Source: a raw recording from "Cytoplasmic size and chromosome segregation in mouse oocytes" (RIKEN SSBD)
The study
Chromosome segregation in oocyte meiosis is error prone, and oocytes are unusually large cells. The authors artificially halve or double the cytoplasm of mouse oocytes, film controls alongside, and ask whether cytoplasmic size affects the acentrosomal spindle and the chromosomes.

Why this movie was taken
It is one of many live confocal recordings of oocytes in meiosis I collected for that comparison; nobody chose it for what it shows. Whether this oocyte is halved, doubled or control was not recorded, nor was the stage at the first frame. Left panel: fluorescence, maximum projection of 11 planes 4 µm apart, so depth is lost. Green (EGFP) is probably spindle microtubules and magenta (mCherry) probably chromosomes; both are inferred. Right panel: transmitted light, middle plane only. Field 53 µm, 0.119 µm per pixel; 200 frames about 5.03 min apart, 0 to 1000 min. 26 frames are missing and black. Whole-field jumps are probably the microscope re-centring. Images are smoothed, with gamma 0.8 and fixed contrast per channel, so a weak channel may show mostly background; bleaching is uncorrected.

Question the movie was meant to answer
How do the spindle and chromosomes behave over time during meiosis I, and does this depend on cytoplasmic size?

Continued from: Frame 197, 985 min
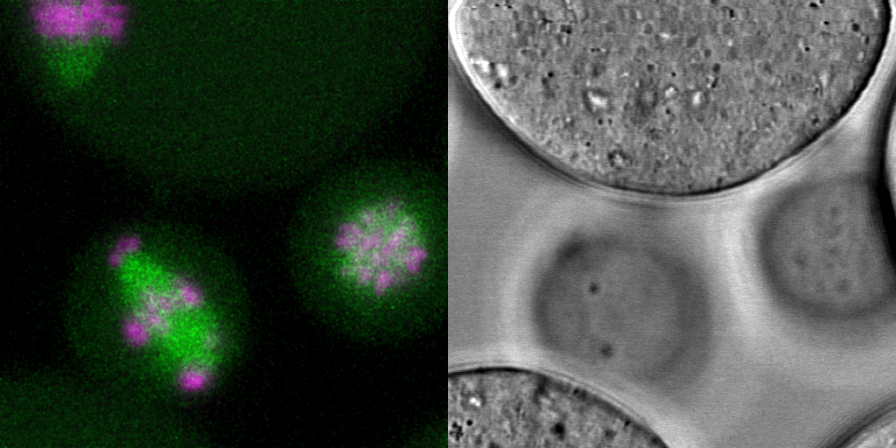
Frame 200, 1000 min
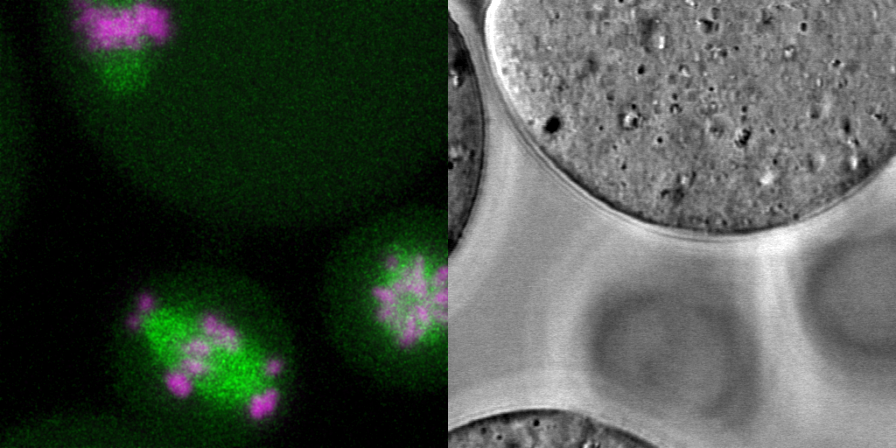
The neighbouring oocyte ends the recording still holding its meiosis II chromosomes in a compact plate, with no sister separation nearly four hours after its bridge disappeared. Microtubules are visible on both sides at 995 min, although the spindle lies partly outside the field. This fits metaphase II arrest, which normally awaits a fertilisation calcium signal to destroy Emi2. Of the first oocyte only cytoplasm remains in view, so its own final state is unknown.

The neighbour's polar body shows its rosette at 985 min, a rough band flanked by microtubules with one outlier at 995 min, and a rosette again at 1000 min. Such quick reversal fits a rolling bipolar spindle better than repeated rearrangement, and supports the end-on reading.

The original polar body's spindle turns slightly but keeps its length, with chromosomes still stranded at both poles. Two separate bodies now show at one pole, probably because the view changed.

The first oocyte completed meiosis I without an obvious laggard, but without its recorded cytoplasmic size or a chromosome count, it cannot by itself show a size effect.

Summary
The oocyte starts in prophase I arrest (0 min) and loses its germinal vesicle between 20 and 30 min. Microtubules appear around the condensed chromosomes only by 60 min, and an elongated cluster rounds into a ball by 111 min. Known mechanisms, MTOCs and Ran-GTP, probably drive this centriole-free assembly. Chromosomes ring the microtubules for hours, probably as a prometaphase belt seen near end-on: at 312–327 min the assembly turns to show a belted barrel about 18 µm long. A plate-like band is clear by 503 min. Homologues separate from 523–528 min. The furrow squeezes the midzone to a thin bridge (598 min), which disappears by 613 min. The oocyte re-forms a two-ended spindle by 633–638 min without visible nuclei, and its polar body builds one by 668 min.

A neighbouring oocyte loses its own bridge around 774 min, two and a half hours later, and has a two-ended spindle by 789 min. The first oocyte's spindle leaves the field by 804 min with only a loose band shown. The tight metaphase II plate held to 1000 min belongs to the neighbour.

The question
The movie answers the question partly. It shows the behaviour over time: slow spindle assembly and congression (60–518 min), anaphase onset about eight hours after envelope breakdown, homologue separation to about 27–28 µm, and no obvious laggard (528–598 min). The spindle centre moves from 1–2 µm off the cell centre (312–357 min) to 13–15 µm by 518 min, which fits migration to the cortex. Rolling and projection obscure when bipolarity arose, how much of that shift is migration and how well chromosomes aligned; without chromosome counts or kinetochores, accurate segregation cannot be claimed.

It does not answer whether size matters. The roughly 53 µm outline at 0 min suggests a halved oocyte, but treatment is unrecorded and there is no matched control. Two other recordings of about 55–57 µm oocytes show similar stages, one with anaphase about 6.5 h after envelope breakdown, so timing varies even at similar size. Polar bodies are not a clean size comparison because their composition and stage also differ.

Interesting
1. The polar body maintains a bipolar spindle with chromosomes stranded near both poles (784–1000 min). Polar bodies in two other recordings do much the same, so this is not a freak of one cell. Checkpoint activity from mono-oriented attachments, or inherited Emi2–Mos activity, could hold it there. I am confident of the spindle and misplaced chromosomes, not the cause. Mad2 and kinetochore imaging, checkpoint inhibition and Emi2 depletion would test this.

2. Meiosis II spindles become two-ended within about 25 min of bridge loss in the first oocyte and about 20 min in its neighbour, whereas an elongated meiosis I spindle was first seen nearly five hours after envelope breakdown. Retained microtubules, active CDK1 or the Prc1-rich cytoplasm of meiosis II (PMC7253481) could speed assembly. Confidence is moderate because end-on views may have hidden earlier poles; another recording shows a meiosis I barrel by about 110 min. Three-dimensional pole tracking and brief microtubule depolymerisation after anaphase would test it.

3. The spindle lay parallel to the nearest visible cortex at 518–528 min, then pointed into the polar body by 543 min, so it probably rotated during anaphase, a disputed route in meiosis I (PMC6168559). The polar body is about 22 µm wide, 0.42 of the oocyte's diameter, matching the 0.41–0.43 of control oocytes (PMC7341875), so late rotation did not visibly cost asymmetry and polar-body size seems to scale with the cell. The ratio is well supported, the rotation moderately, the scaling speculative. Measure three-dimensional spindle angle and polar-body volume in halved, control and doubled oocytes, and perturb actin.

